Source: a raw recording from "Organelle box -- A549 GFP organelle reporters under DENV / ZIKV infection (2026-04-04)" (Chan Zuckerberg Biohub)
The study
Live human A549 lung adenocarcinoma cells, each well carrying one GFP-tagged organelle marker, were imaged in 3D on a spinning-disk confocal, uninfected or infected with Dengue or Zika virus. The collection lets organelles be compared across these conditions over time. This marker was filmed in two wells per condition, 18 fields each.

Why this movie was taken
It is one of the Zika fields, from well B6; it was not chosen for what it shows and may be uneventful. Left panel: GFP-tagged GOLGA2, a Golgi marker, as the archive's maximum projection, which may not span the full cell depth; shown reduced in size with gamma 0.7, and the brightest parts can saturate. Right panel: label-free phase of the same field, one plane, reconstructed from brightfield. Scale 0.352 µm per pixel. Five frames, at 0, 6, 12, 18 and 24 h after the first; filming began a few hours after virus was added, exact delay and dose not given. No channel reports which cells are infected. Cells can move, divide or detach unseen between frames. No correction for bleaching, drift or focus was added. Uninfected and Dengue movies share the layout and fixed contrast.

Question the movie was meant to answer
Do the distribution and brightness of the Golgi marker, and the shape and number of the cells, change or stay the same over 24 h in a Zika-exposed well, and how does this compare with uninfected wells?

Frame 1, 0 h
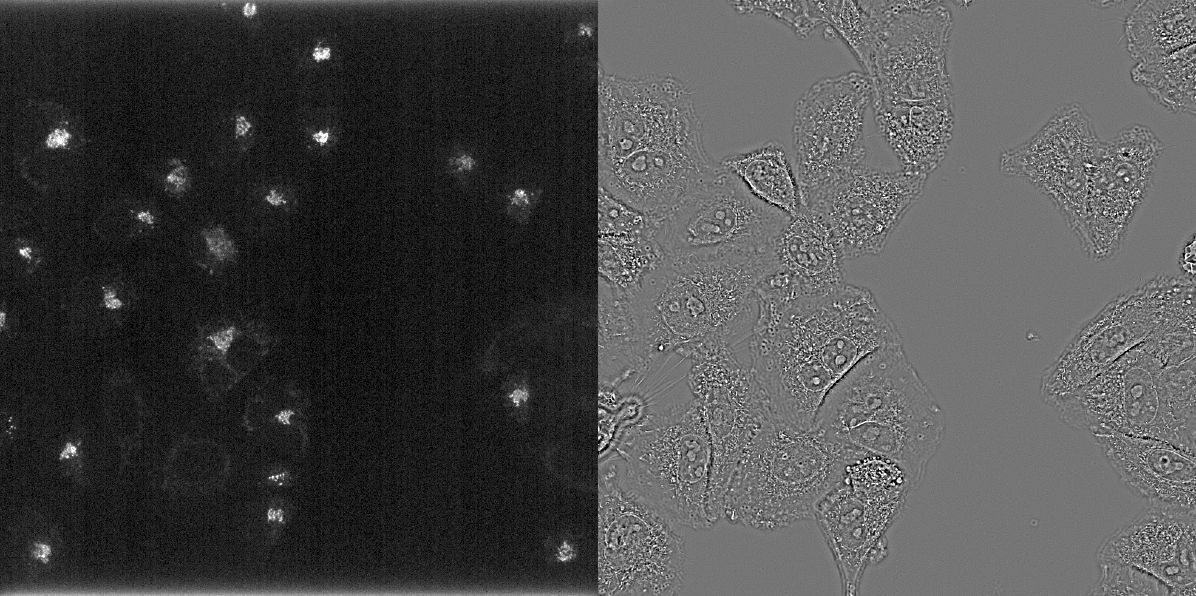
These A549 lung epithelial cells carry GFP on GOLGA2 (GM130), a matrix protein on the cytoplasmic face of the cis-Golgi that helps tether incoming vesicles from the ER and link stacks into a ribbon. Microtubules and dynein normally hold that ribbon beside the nucleus. Zika replicates on ER membranes, and its particles mature as they pass through the Golgi, so the experiment asks whether infection disperses, compacts or dims this organelle as cells survive or die.

At this point, already a few hours after virus was added, most cells keep one compact, mottled Golgi near the nucleus, while they lie flat in loose islands with distinct nucleoli. Golgi organisation already varies: one cell in the main island has a dimmer, more spread Golgi, and a large, apparently binucleate cell gathers its Golgi beside its two nuclei. Faint perinuclear signal in some cells is probably non-Golgi GOLGA2 or background.

Two cells look different. One at the left edge is contracted, with thin fibres and only weak, scattered puncta, fitting either division or detachment; another, lower in the island, is packed with coarse granules or vacuoles, perhaps from stress. Neither can be attributed to Zika, since infection is unmarked and such cells could occur in uninfected wells.

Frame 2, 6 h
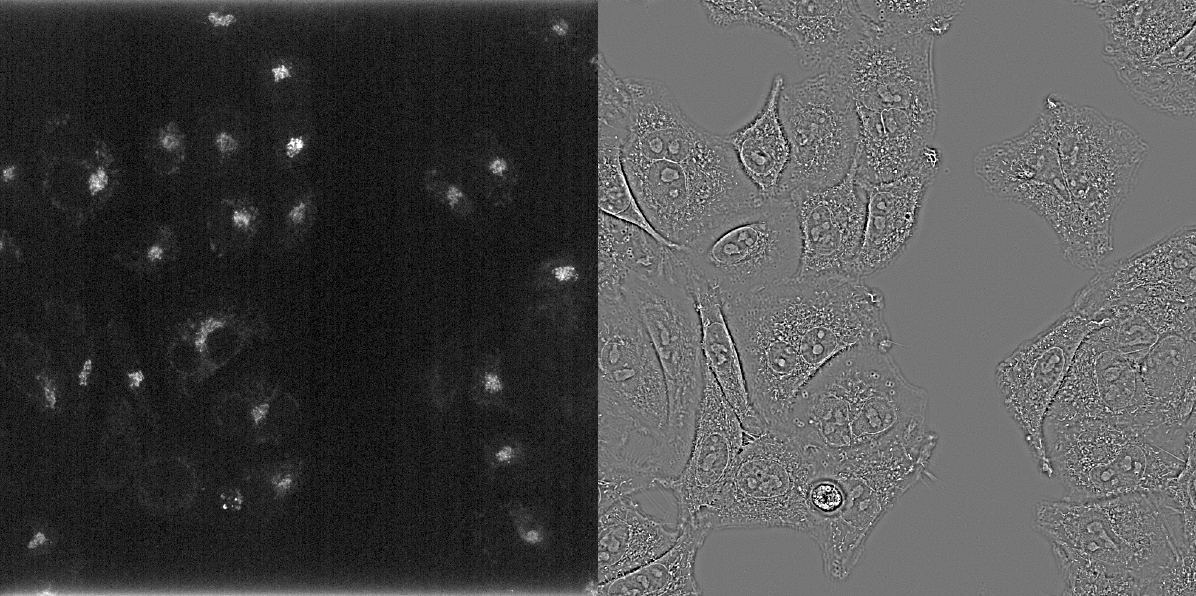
Over these six hours most cells keep a compact, perinuclear Golgi and stay attached, so there is no field-wide dispersal of GOLGA2. The binucleate cell rearranges its Golgi from a clump into a curved band hugging one nucleus, and the dim, spread Golgi seen earlier is no longer evident, perhaps because it recompacted. Both fit normal remodelling as cells move.

The contracted cell at the left edge is gone, and elongated, flat cells with elongated but intact Golgis occupy that area. Division followed by respreading is plausible, since mitotic cells disperse the Golgi and daughters rebuild it, but detachment with neighbours moving in is also possible.

Where the granule-packed cell lay, a small, round, refractile body now sits on or within a spread neighbour, carrying a few bright, separate GOLGA2 puncta. It is probably that cell, shrinking and dying as its Golgi breaks up; in apoptosis, caspases cleave golgins. One such cell cannot be assigned to Zika.

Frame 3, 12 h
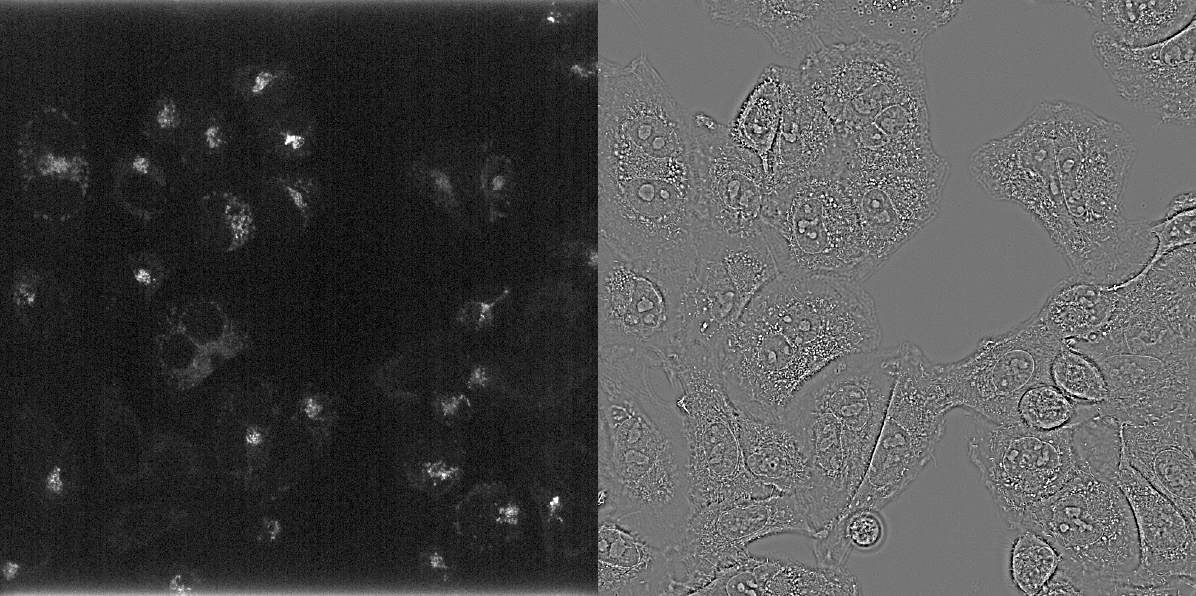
Golgi organisation now diverges between cells. The central binucleate cell has lost its curved band, leaving dim, diffuse GOLGA2 around both nuclei, yet it stays flat and attached, so mitosis or late apoptosis is unlikely. Its peak brightness falls by about 60% in six hours while its total signal falls only about 15%, so the marker is mostly redistributed, on small membranes or released into the cytoplasm. Neighbouring Golgis remain crisp, so bleaching or defocus does not explain this. A second binucleate cell, near the left edge, has spread its clump between its nuclei, with puncta around their rims and little loss of total signal, and another cell has loosened its Golgi into a crescent of separate puncta.

In other cell lines, Zika and dengue infection disperse GM130 [PMC8648732], but stress or remodelling in large binucleate cells could look similar, and many neighbours keep compact Golgis. The isolated pair also shows dimmer, more spread Golgis.

Cells have migrated enough to bridge the two islands. In the right island, two adjacent rounded cells of similar size each hold their own Golgi; they are probably daughters that have rebuilt it after division, although contraction is possible. The probable dying body persists at the island's edge, so it more likely lay on its neighbour than within it.

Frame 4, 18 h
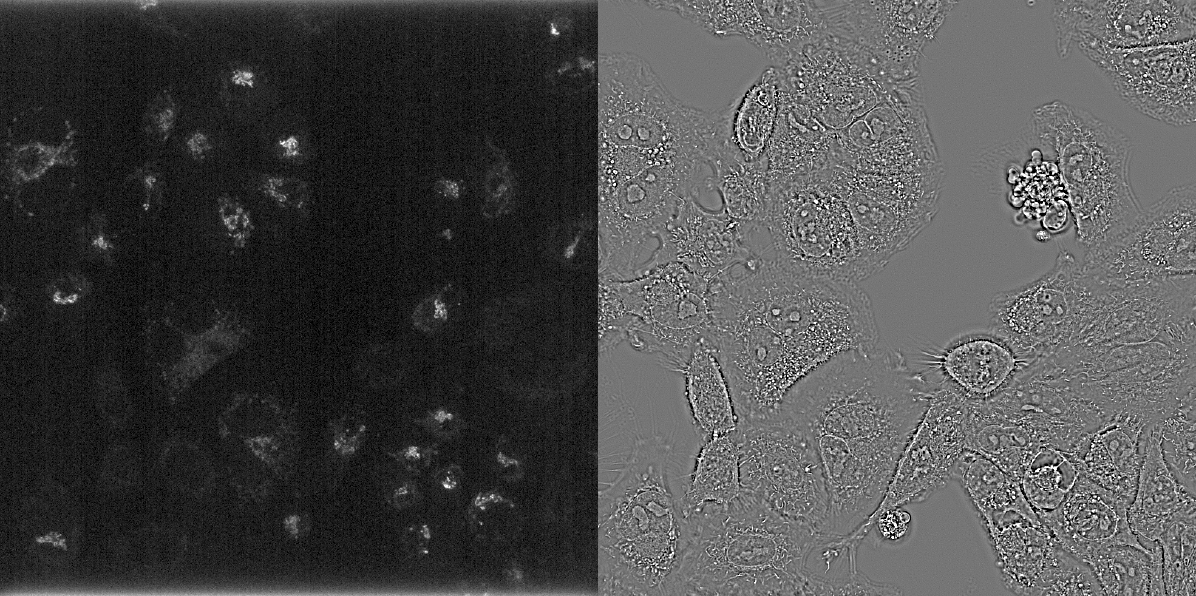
One cell now dies openly. In the isolated pair, one partner has collapsed into a cluster of blebs, while the other stays flat with a dim, spread Golgi. The blebbing fits apoptosis, in which actomyosin contraction breaks up the cell; a small GOLGA2 clump remains in the debris. Both partners had loosened Golgis at 12 h, but only one died, so loosening alone did not predict death.

Golgi remodelling also progresses in living cells. The left binucleate cell now wraps its Golgi in a ring around a finely granular, non-nuclear zone between its two nuclei, with puncta among coarse granules outside. In Zika-infected astrocytoma cells the ER condenses into a juxtanuclear viroplasm and GM130 often lies around its surface [PMC8699624], so this zone may be one, though a displaced centrosomal region is possible. The central binucleate cell's GOLGA2 is almost featureless, and a third binucleate cell, in the middle of the sheet, has turned its compact Golgi into a dim, loose network. Neighbours, especially the crowded small cells at lower right, keep bright Golgis, so the response is cell-specific.

Among those small cells, one now has large, smooth compartments pressed around its centre, probably vacuoles, while its Golgi stays bright and compact.

A spiky cell bridging the islands is rounding up on retraction fibres, perhaps for mitosis or detachment. Its GOLGA2 was already faint there at 12 h, so this is not new Golgi loss.

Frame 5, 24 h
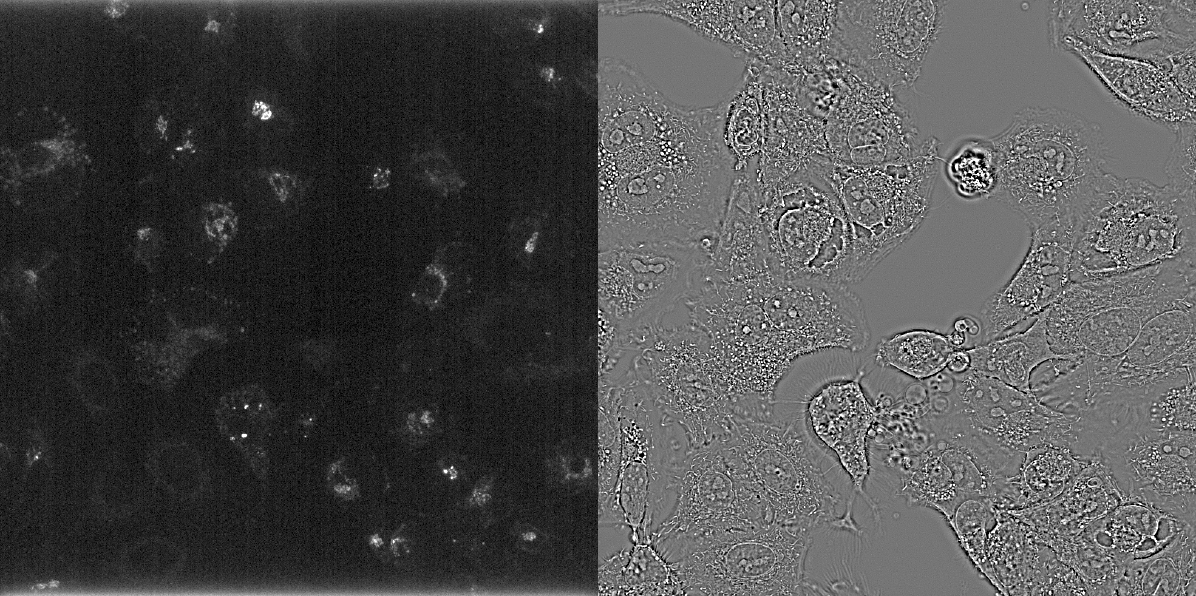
Vacuolation, contraction and damage now spread beyond the isolated pair, while most of the sheet survives. Two cells in the upper sheet and one at lower right have swollen, smooth compartments curved around their nuclear region. These are probably cytoplasmic vacuoles, although gaps between overlapping cells are possible. Zika infection can dilate the ER into such vacuoles and lead to paraptosis-like death [PMC6971992]; their membrane is unmarked here. One upper cell has an open GOLGA2 mesh beside its nucleus, while the lower-right cell keeps a compact Golgi, so vacuolation does not require Golgi breakup.

A cell in the middle has pulled in to a body with a trailing tail. It is probably the binucleate cell with the loose Golgi network, although a tailed neighbour is possible. It carries a few intense GOLGA2 puncta over dim signal, suggesting Golgi breakup during retraction, with vesicular debris beside it. The spiky cell is narrower and beside round blebs, which favours injury, though an unseen division remains possible. The blebbed partner has condensed into a compact corpse, while its flat companion keeps a dim, spread Golgi. The older dying body is no longer in place.

The central binucleate cell remains flat, its faint GOLGA2 unevenly distributed with scattered puncta, favouring dispersed membranes over complete release. The left binucleate cell's Golgi ring loosens, and a right-island cell now curves its Golgi around a granular zone beside its nucleus, another possible viroplasm. Other cells keep bright, compact Golgis, so the response stays cell-specific.

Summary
GOLGA2 (GM130) sits on cis-Golgi membranes, where it helps tether incoming vesicles and link stacks into a ribbon; microtubules and dynein normally hold that ribbon near the nucleus. Zika is known to replicate on ER membranes and mature through the Golgi.

At 0 and 6 h, most clearly labelled cells kept a compact Golgi. One granule-packed cell probably shrank into a dying body with separate GOLGA2 puncta by 6 h. From 12 h, cells diverged: the central binucleate cell changed from a curved Golgi band to dim, diffuse signal, mostly by redistribution at first, and another binucleate cell spread its Golgi, then wrapped it around a granular zone between its nuclei by 18 h. Both stayed attached. Both partners of an isolated pair loosened their Golgis by 12 h, but only one was blebbing at 18 h and condensed into a corpse by 24 h. Probable vacuoles appeared in a small cell at 18 h and in three cells at 24 h, when a contracted, tailed cell also carried intense puncta. Meanwhile the islands joined as cells migrated, and many neighbours kept compact, bright Golgis.

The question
GOLGA2 distribution changed in a subset of cells: the 0 and 6 h frames show mostly compact Golgis, and the 12, 18 and 24 h frames show dimming, loosening, rings and scattered puncta beside bright, intact ones. Total Golgi signal in the field fell to about 0.6 of its starting value, while the number of labelled Golgis hardly changed (about 25 to 27) and cell cover rose from about 67% to 89%. Cell shape changed by spreading and migration, blebbing at 18 h, and vacuolation and contraction by 24 h. Labelled Golgis miss poorly labelled cells, and movement across the field edge prevents an exact count of gain or loss.

Three uninfected fields from two wells behaved differently. They filled to 97–100% cover, labelled Golgis about doubled (19–22 to 38–51), total Golgi signal rose 1.4- to 1.7-fold, and almost all Golgis stayed compact, with dispersed puncta mainly in dividing cells. Signal per Golgi fell there too, so dimming alone is not specific to Zika, although the brightest part of a typical Golgi fell less (8–20%, against 36% here). Another field of this well and one from the second Zika well gained labelled Golgis (14 to 23 and 27 to 39), with total signal at 1.5 and 0.9 of the start, so this field is the weakest of the three. Both also showed blebbed bodies and probable vacuoles late, which the uninfected fields did not clearly show for vacuoles; occasional dying cells occurred there as well. Late Golgi loosening and vacuolation therefore accompany Zika exposure in these few fields, but which cells were infected is not reported.

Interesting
1. Three binucleate cells loosened their Golgis. Two stayed flat to 24 h; the third probably became the contracted, tailed cell. Large or polyploid cells may hold a ribbon less firmly, or these may be infected. Dispersal is fairly certain; a link to binucleation is weak, and large cells in uninfected fields kept bright Golgis. Score nuclei, Golgi spread and viral envelope or NS3 staining in Zika and uninfected wells, adding a trans-Golgi marker to separate fragmentation from GOLGA2 release.

2. The left binucleate cell at 18 h and a right-island cell at 24 h curve their Golgis around a granular zone outside the nucleus; the Golgi ring examined in an uninfected cell encloses the nucleus instead. In Zika-infected astrocytoma cells the Golgi associates with the core and surface of a juxtanuclear viroplasm [PMC8699624]. Confidence in the geometry is good, in the identity low. Staining for double-stranded RNA and envelope would test it.

3. A lower-left cell shows only a faint perinuclear ring at 0 h, and a similar ring persists there through 24 h. It probably expresses little tagged GOLGA2, with autofluorescence or background visible instead, so dim Golgi signal need not mean virus-induced loss; similar faint rings occur in uninfected wells. Confidence is moderate; identity between frames is probable. Antibody staining for endogenous GM130 would test it.

4. Smooth compartments curve around the nuclear region of cells at lower right at 18 h and in the upper sheet and lower right at 24 h. They are probably large vacuoles, reported as ER-derived in Zika infection [PMC6971992], although one cell overlapping another is possible. Confidence is moderate. Membrane labelling with z-stacks, ER and lysosome markers, and frequent imaging would distinguish them.

